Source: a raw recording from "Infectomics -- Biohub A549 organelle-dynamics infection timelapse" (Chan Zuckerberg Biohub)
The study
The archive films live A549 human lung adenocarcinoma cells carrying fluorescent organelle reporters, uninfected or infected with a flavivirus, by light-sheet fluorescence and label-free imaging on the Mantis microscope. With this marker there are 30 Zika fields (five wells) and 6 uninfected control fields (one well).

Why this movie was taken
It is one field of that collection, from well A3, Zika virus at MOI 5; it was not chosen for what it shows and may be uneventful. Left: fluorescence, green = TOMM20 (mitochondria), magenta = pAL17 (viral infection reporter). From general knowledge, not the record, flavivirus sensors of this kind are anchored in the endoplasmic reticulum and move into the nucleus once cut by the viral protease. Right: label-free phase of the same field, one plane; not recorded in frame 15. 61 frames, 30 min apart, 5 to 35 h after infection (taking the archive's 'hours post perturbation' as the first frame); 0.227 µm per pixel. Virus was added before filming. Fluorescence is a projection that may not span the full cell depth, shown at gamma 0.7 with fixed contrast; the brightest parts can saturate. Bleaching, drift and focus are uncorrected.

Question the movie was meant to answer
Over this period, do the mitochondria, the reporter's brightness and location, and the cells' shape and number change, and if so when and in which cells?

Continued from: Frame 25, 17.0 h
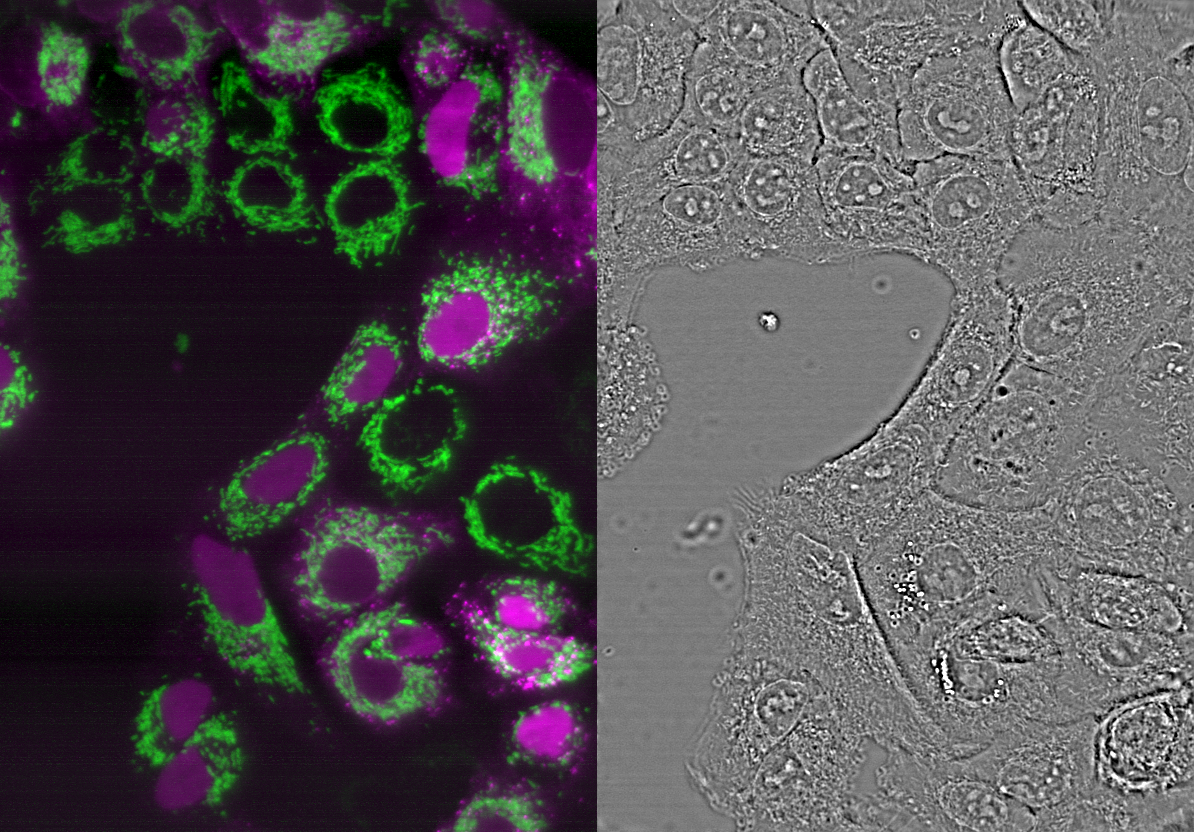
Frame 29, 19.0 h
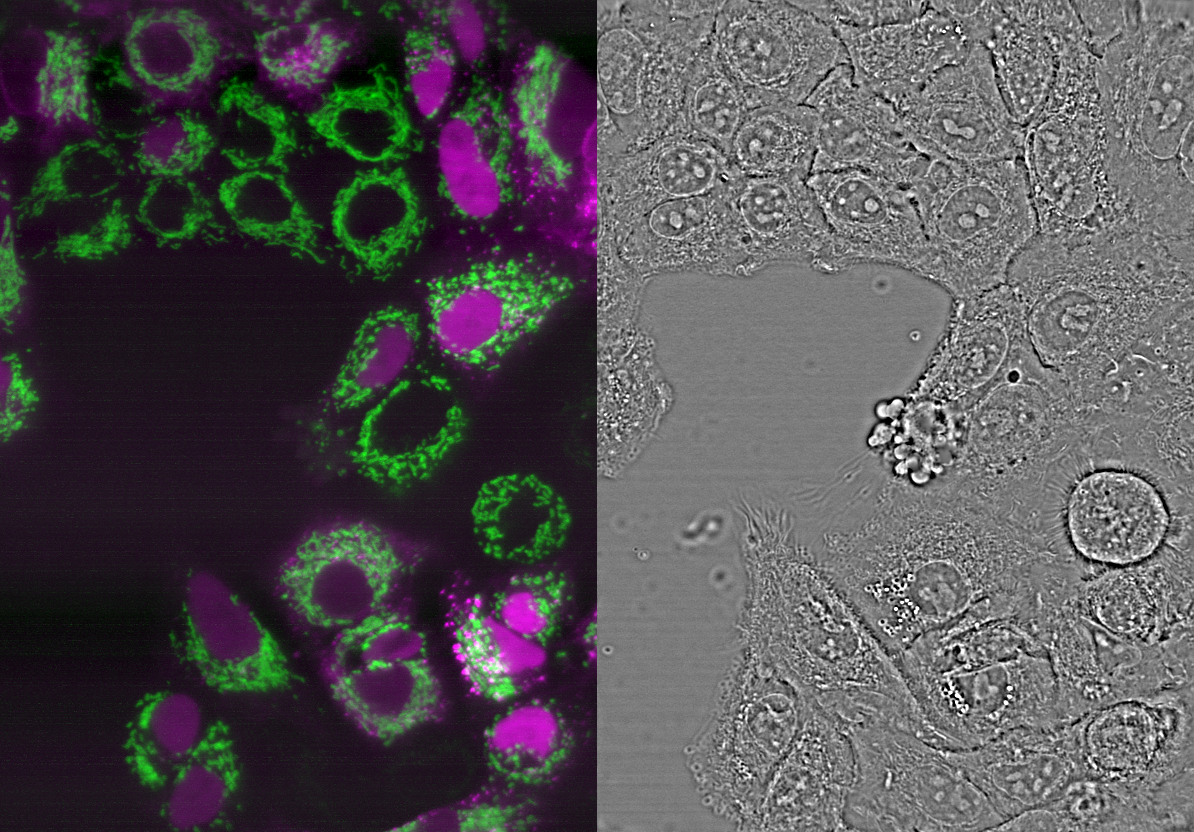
The first clear cell death occurs, while other cells continue to divide. A modestly pAL17-positive cell at the substrate edge, between the central pair and the elongated cell, still has a spread body and threadlike mitochondria at 18 h. By 18.5 h it has shrunk, blebbed and clumped its mitochondria; at 19 h it is a ball of blebs on retraction fibres, with almost no fluorescence, either lost or lifted out of the imaged depth. This suggests apoptosis, with caspase-driven actomyosin contraction. Its reporter was never very bright, but it had moved: nuclear pAL17 about equalled cytoplasmic pAL17 at 11 h and was more than twice as strong by 18 h. Infection is therefore likely in this cell, although its role in the death is not shown.

The reporter-negative cell to its right rounds smoothly at 19 h, with retraction fibres and dispersed mitochondria, probably entering mitosis.

The contracted lower-right cell flattens again and shows more mitochondria, so the contraction was reversible. Its nucleus stays bright as it spreads, favouring sensor cleavage over thickness. The upper cell of the central pair also keeps its strong nuclear signal, with TOMM20 networks intact.

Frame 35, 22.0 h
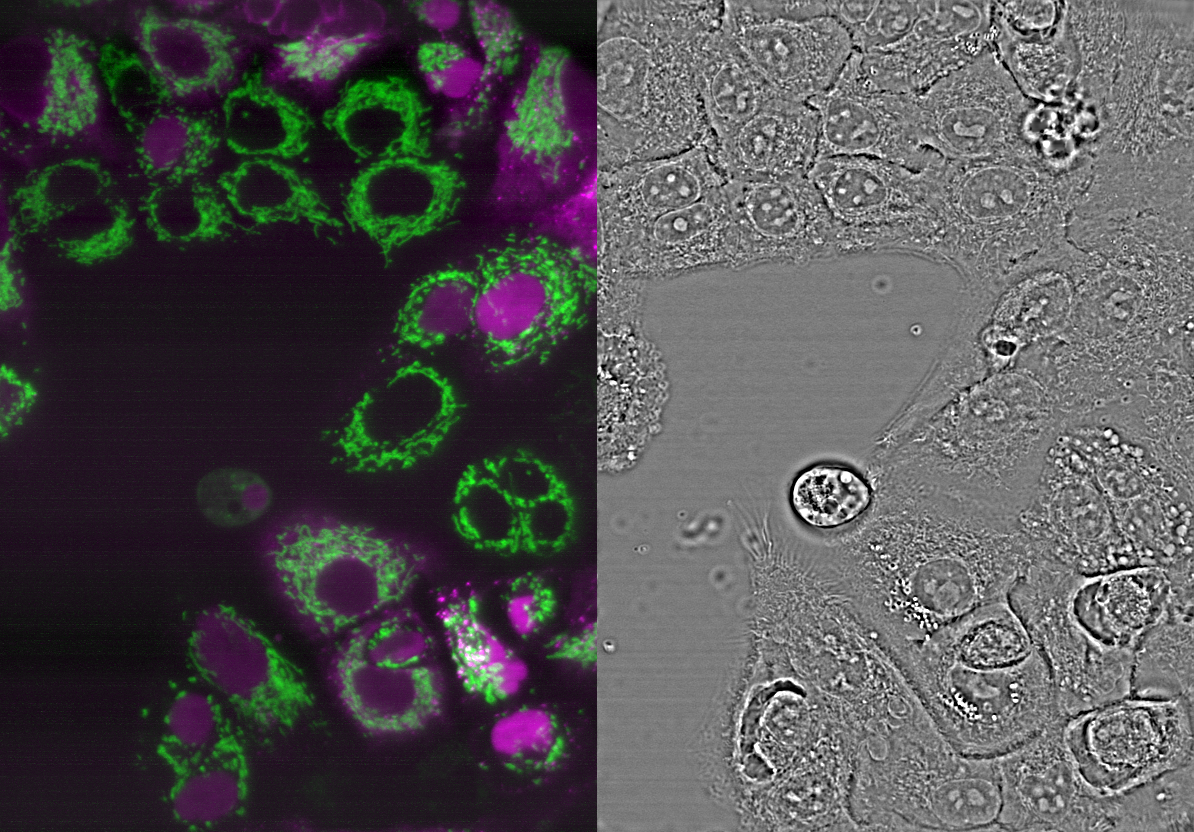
Death takes a second cell whose reporter had moved to the nucleus. The tall upper cell, its nucleus brighter than its cytoplasm since about 10 h, still looks intact at 19.5 h. By 20 h it is a cluster of blebs with no spread nucleus, and its pAL17 soon sits in small condensed bodies, suggesting rapid apoptosis with nuclear breakup about ten hours after activation.

The first dying cell stretches on a tether, then becomes a smooth ball by 22 h with diffuse TOMM20 and one compact pAL17 body. Probably its membrane and organelles are failing after apoptosis. Its mitochondria were visible again at 19.5 h, so the faintness at 19 h was partly imaging depth.

The rounded reporter-negative cell splits three ways at 19.5 h and respreads with three nuclei, probably after tripolar mitosis with incomplete cytokinesis. Refractile vesicles collect around its margin, while its mitochondria remain threadlike.

Among living cells with shifted reporter, mitochondria diverge. The central pair's upper cell keeps an extended TOMM20 network, but TOMM20 in the elongated cell and lower-left pair has fallen by nearly half since 13 h, against about a quarter or less in the reporter-negative patch and granular cells. Bleaching is shared, so these cells may be losing mitochondrial mass or the marker.

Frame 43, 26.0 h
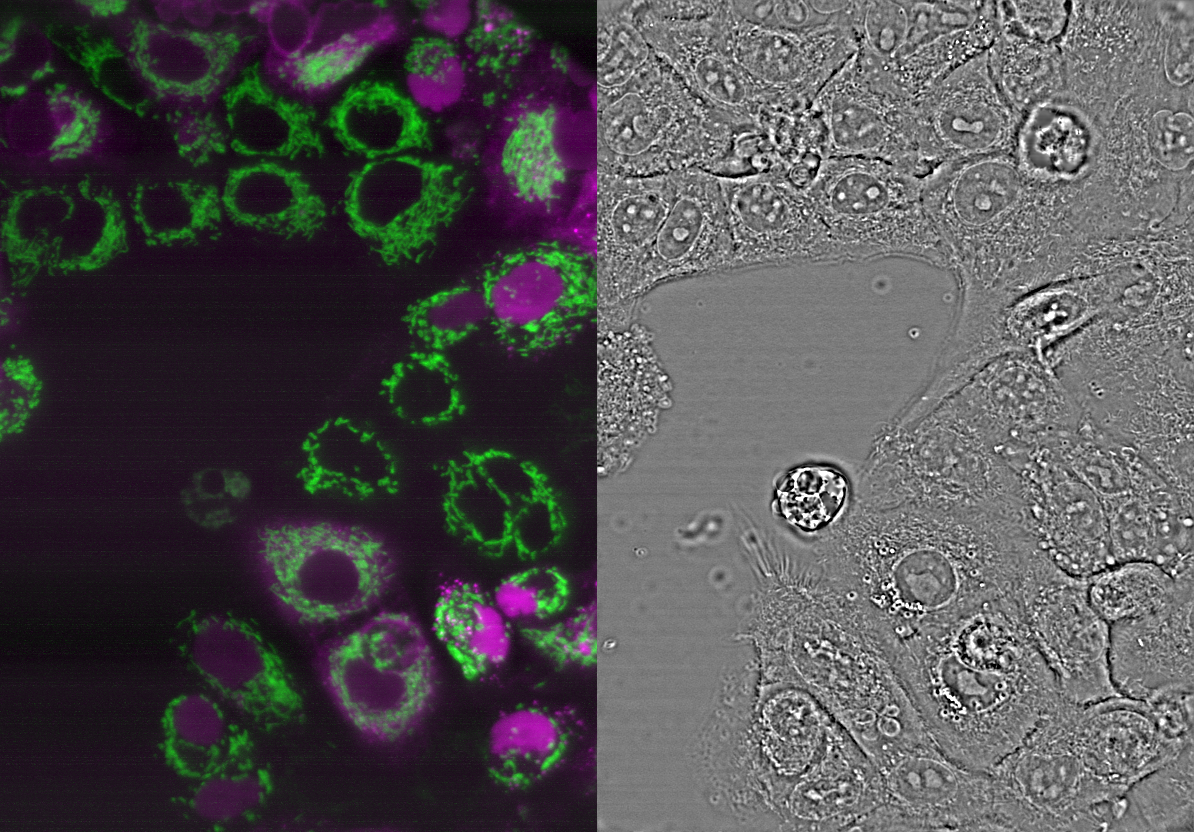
The population keeps both dividing and dying. The reporter-negative cell below the central pair rounds by 23.5 h with its mitochondria in short pieces, and by 24 h two daughters each hold a nucleus and their own mitochondria. Short pieces are expected in mitosis, when Drp1-driven fission helps share mitochondria out.

In the upper-left patch, a modestly pAL17-positive cell contracts into a refractile rim by about 23.5 h and is a cluster of blebs by 26 h, its nuclear signal lost, probably abrupt apoptosis. Its reporter, cytoplasmic and punctate early on, had become almost wholly nuclear, and its mitochondria had broken into dots, so infection is likely.

The smaller daughter of the 14.5 h division dies as well. It lies tightly curved against the lower granular cell's nucleus, ringed by its own mitochondria at 25 h; by 25.5 h its nuclear pAL17 is lost and its mitochondria clump, and by 26 h only hazy TOMM20 remains. The granular cell keeps its network.

The tall cell's blebs merge into a rounder body, and the first corpse loses its pAL17 body by 25.5 h while its TOMM20 fades, consistent with membrane failure. The central pair's upper cell and the lower-right cell stay attached with bright nuclei, so reporter activation does not bring prompt death.

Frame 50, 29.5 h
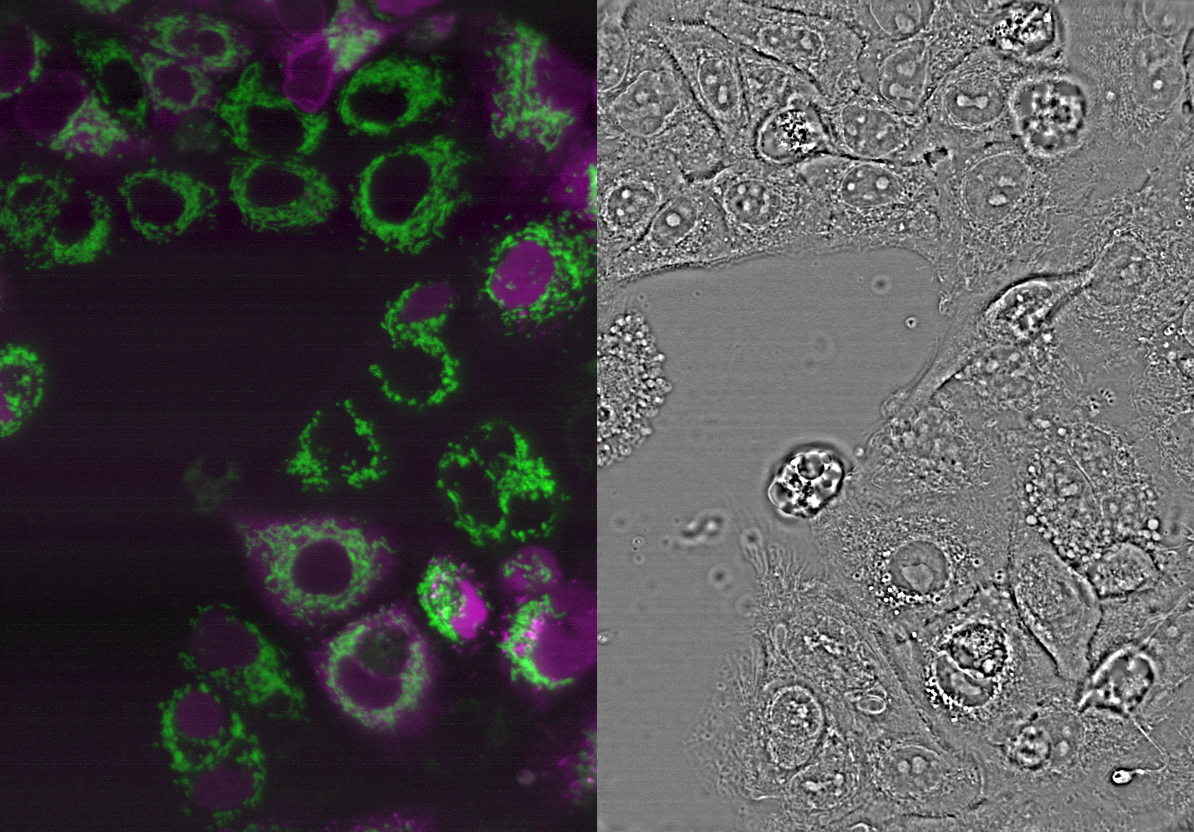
Death now takes the lower-right infection candidate, and quickly. Its bright pAL17 nucleus is intact at 26 h, but by 26.5 h the cell has collapsed around a shrunken reporter body, and by 27 h it is a cluster of blebs with pAL17 in several small spheres. That suggests apoptotic nuclear fragmentation, after roughly 15 h with a bright nucleus, during which its mitochondria had already become sparse bars and rings. A strongly pAL17-positive cell near the top right, probably a daughter of the 16.5 h division, also disappears into blebs by 27 h. Uninfected fields show many divisions but few such deaths, which strengthens the link between reporter activation and death. The central pair's upper cell still keeps a bright nucleus and threadlike TOMM20.

By contrast, a cell at the top whose pAL17 stays cytoplasmic rounds at 27 h and gives two daughters with dark nuclei by 27.5 h, so unshifted cells still divide normally.

The smaller daughter held by the lower granular cell is now a refractile ball of diffuse TOMM20 without pAL17, probably a dead engulfed or overlapped cell being broken down. Its larger sister loses nuclear pAL17 to the level of its cytoplasm between 28 and 29.5 h, perhaps as the nucleus fails. The left daughter of the 24 h division still has short mitochondria, so its fragmentation has outlasted mitosis.

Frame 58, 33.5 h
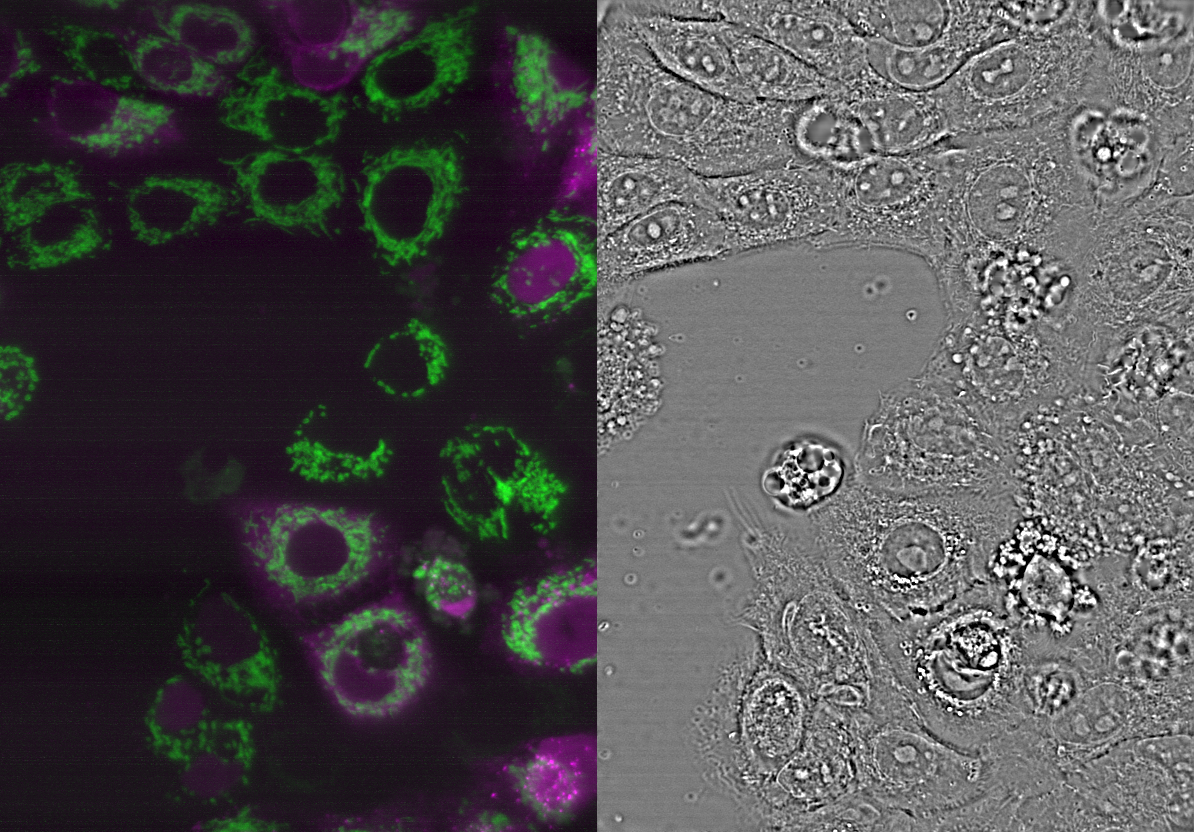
Death accelerates among cells with shifted reporter, with three collapsing in four hours. The larger daughter of the 14.5 h division, whose pAL17 had already left its nucleus, is blebbing by 30.5 to 31 h, so both daughters of that suspected infected cell have now died. The central pair's lower cell, long drawn out thin and refractile along the substrate edge, is intact at 32 h and blebbing by 32.5 h. The compact, bright-nucleus cell right of the granular pair, which moved in from the right edge before 15 h, follows by 33 h. Each loses most or all of its pAL17. This abrupt sequence again suggests apoptosis, with caspases driving contraction and membrane failure releasing the reporter.

Reporter location predicts fate better than its level. The central pair's lower cell was dim when it died, yet its nucleus held nearly three times its cytoplasmic pAL17. The prediction is still imperfect: the upper cell, the elongated cell and the lower-left pair also have shifted reporter and survive.

The upper reporter-negative patch survives, but its infection status is unknown. Both granular cells survive with nuclei darker than cytoplasm, the lower one still around its refractile body. The left daughter's mitochondria remain short and gather on one side of its nucleus, so its altered network is persistent but not rapidly lethal.

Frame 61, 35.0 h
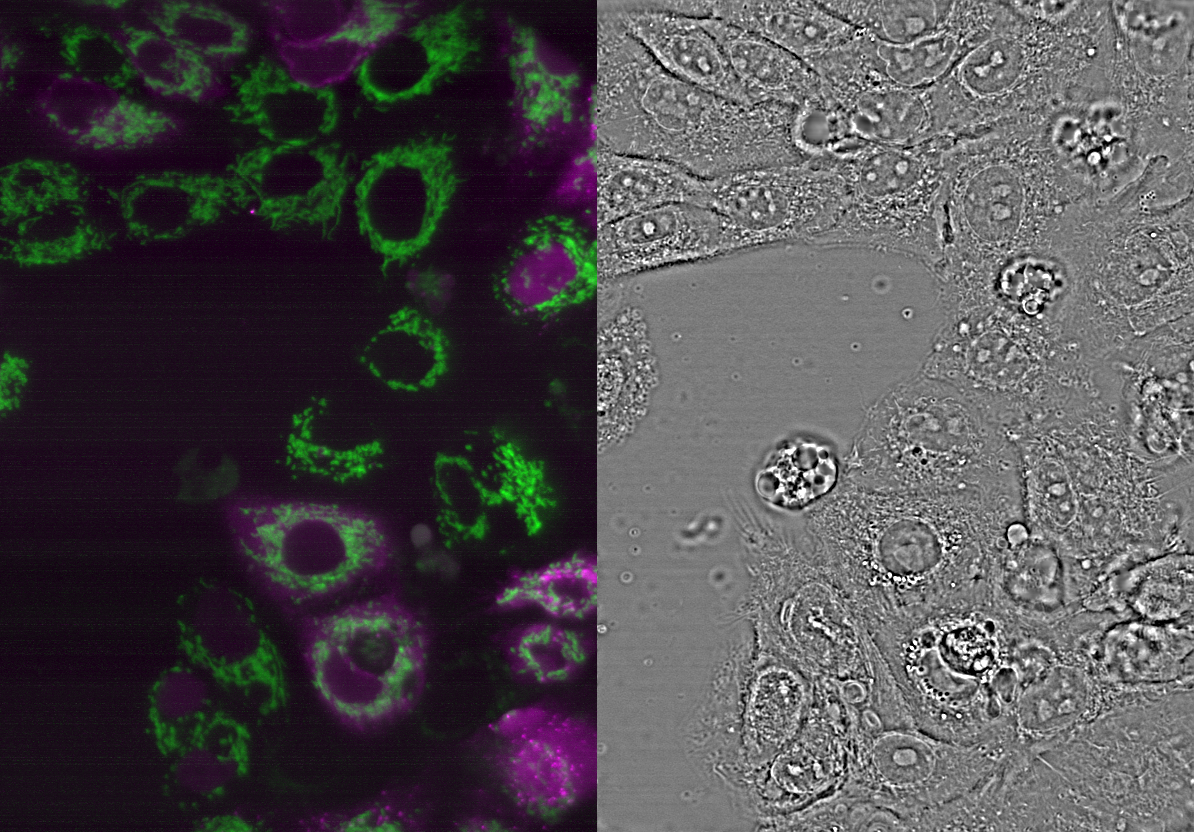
The cell that collapsed right of the granular pair now passes from apoptosis into what looks like secondary necrosis. Its blebs merge into a smooth spindle by 34 h, with diffuse TOMM20 and one pAL17 body. That body disperses by 34.5 h, and by 35 h a pale, blistered remnant has lost nearly all fluorescence, consistent with membrane rupture and no clearance by a neighbour.

The large pAL17-positive cell at the right changes abruptly too. Its broad nucleus, never brighter than its cytoplasm and so showing no sign of activation, narrows at 34.5 h. By 35 h two refractile bodies with separate mitochondrial rings and cytoplasmic pAL17 occupy its place. A fast division or contraction into lobes are both possible; no mitotic rounding was caught.

The central pair's upper cell, both granular cells and the reporter-negative patch survive with mitochondrial networks intact; the elongated cell and lower-left pair survive with dim, sparse TOMM20. Over 35 h, movement of the reporter into the nucleus often, but not always, preceded sudden death by many hours. Uninfected fields kept their nuclei darker than cytoplasm and showed few blebbing deaths, so Zika is the probable cause, though one control well cannot prove it.

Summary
Zika makes its polyprotein at the endoplasmic reticulum. In similar ER-anchored sensors, flavivirus protease, including Zika's, frees a reporter that enters the nucleus (PMC9640912). Until about 8 h the A549 cells crawl and remodel contacts, with threadlike mitochondria and pAL17 dimmer in most nuclei than in cytoplasm. From 8 to 11 h nuclear pAL17 rises while cytoplasmic pAL17 thins in the first cells, and by 17 h most expressing cells followed have shifted, the dim ones included. Two granular cells and some expressers at the margins never do. Cleavage is the likely cause; thickness modifies brightness but does not explain the exchange.

Division continues meanwhile (about 10, 14.5, 16, 24 and 27.5 h; a probable tripolar one at 19.5 h), even in one shifted cell, whose daughters both later die. Deaths begin at 18.5 h, then 20, 25.5, 26, 26.5 and 27 h, and three more at 30.5–33 h. Cells mostly bleb within an hour, suggesting apoptosis, and some corpses later swell and lose reporter, suggesting secondary necrosis. In A549 cells lacking RIG-I, Zika likewise causes shrinkage, blebbing and caspase activation (PMC7349056).

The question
Largely answered. Reporter location changes first: nuclear pAL17 goes from roughly half to nearly equal cytoplasmic level at 5–9 h to two to five times it by 17 h in the shifted cells; compare the 9 and 17 h frames. Overall brightness falls, partly through bleaching. Cell shape changes by reversible motility throughout, then by abrupt blebbing from 18.5 h. Every traced death strikes a cell whose reporter had shifted. Divisions and deaths change cell number in opposite directions; traffic across the field edge prevents a net count. Mitochondria show no general early collapse, but responses differ: threads persist in the central pair's upper cell, break into short pieces before death in the lower-right and upper-left cells, and fade unusually fast in the elongated cell and lower-left pair. Three uninfected fields from one well keep nuclei darker than cytoplasm and show divisions with few blebbing deaths, so infection is the probable cause. Reporter-negative cells still cannot reveal infection.

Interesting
1. Both granular cells keep pAL17 in the cytoplasm to 35 h, as uninfected controls do, and survive. They may be uninfected or virus-resistant. Granular cells also occur in control fields, so the granules, perhaps lipid droplets or lysosomes, are not a sign of infection. The pattern is clear, the meaning uncertain. Stain for NS3 or double-stranded RNA, lipid and LAMP1 after filming.

2. The smaller daughter of the 14.5 h division presses into or over the lower granular cell by 17 h, dies at about 25.5 h and remains there as a refractile body. This could be entosis, or engulfment of a cell that might carry virus, yet the granular cell's reporter stays unshifted. Sure of the association, not of internalisation. Test with z-stacks, membrane and LAMP1 labels, and ROCK inhibition.

3. Shifted cells differ widely in survival: one dies within about ten hours of activation, while the central pair's upper cell, the elongated cell and the lower-left pair live to 35 h. Expressing cells in uninfected fields seldom die, so the sensor alone is not the killer, though it might sensitise infected cells. Few cells support this. Compare survival times across all Zika fields, with a cleavage-resistant sensor, NS3 staining and a caspase reporter.

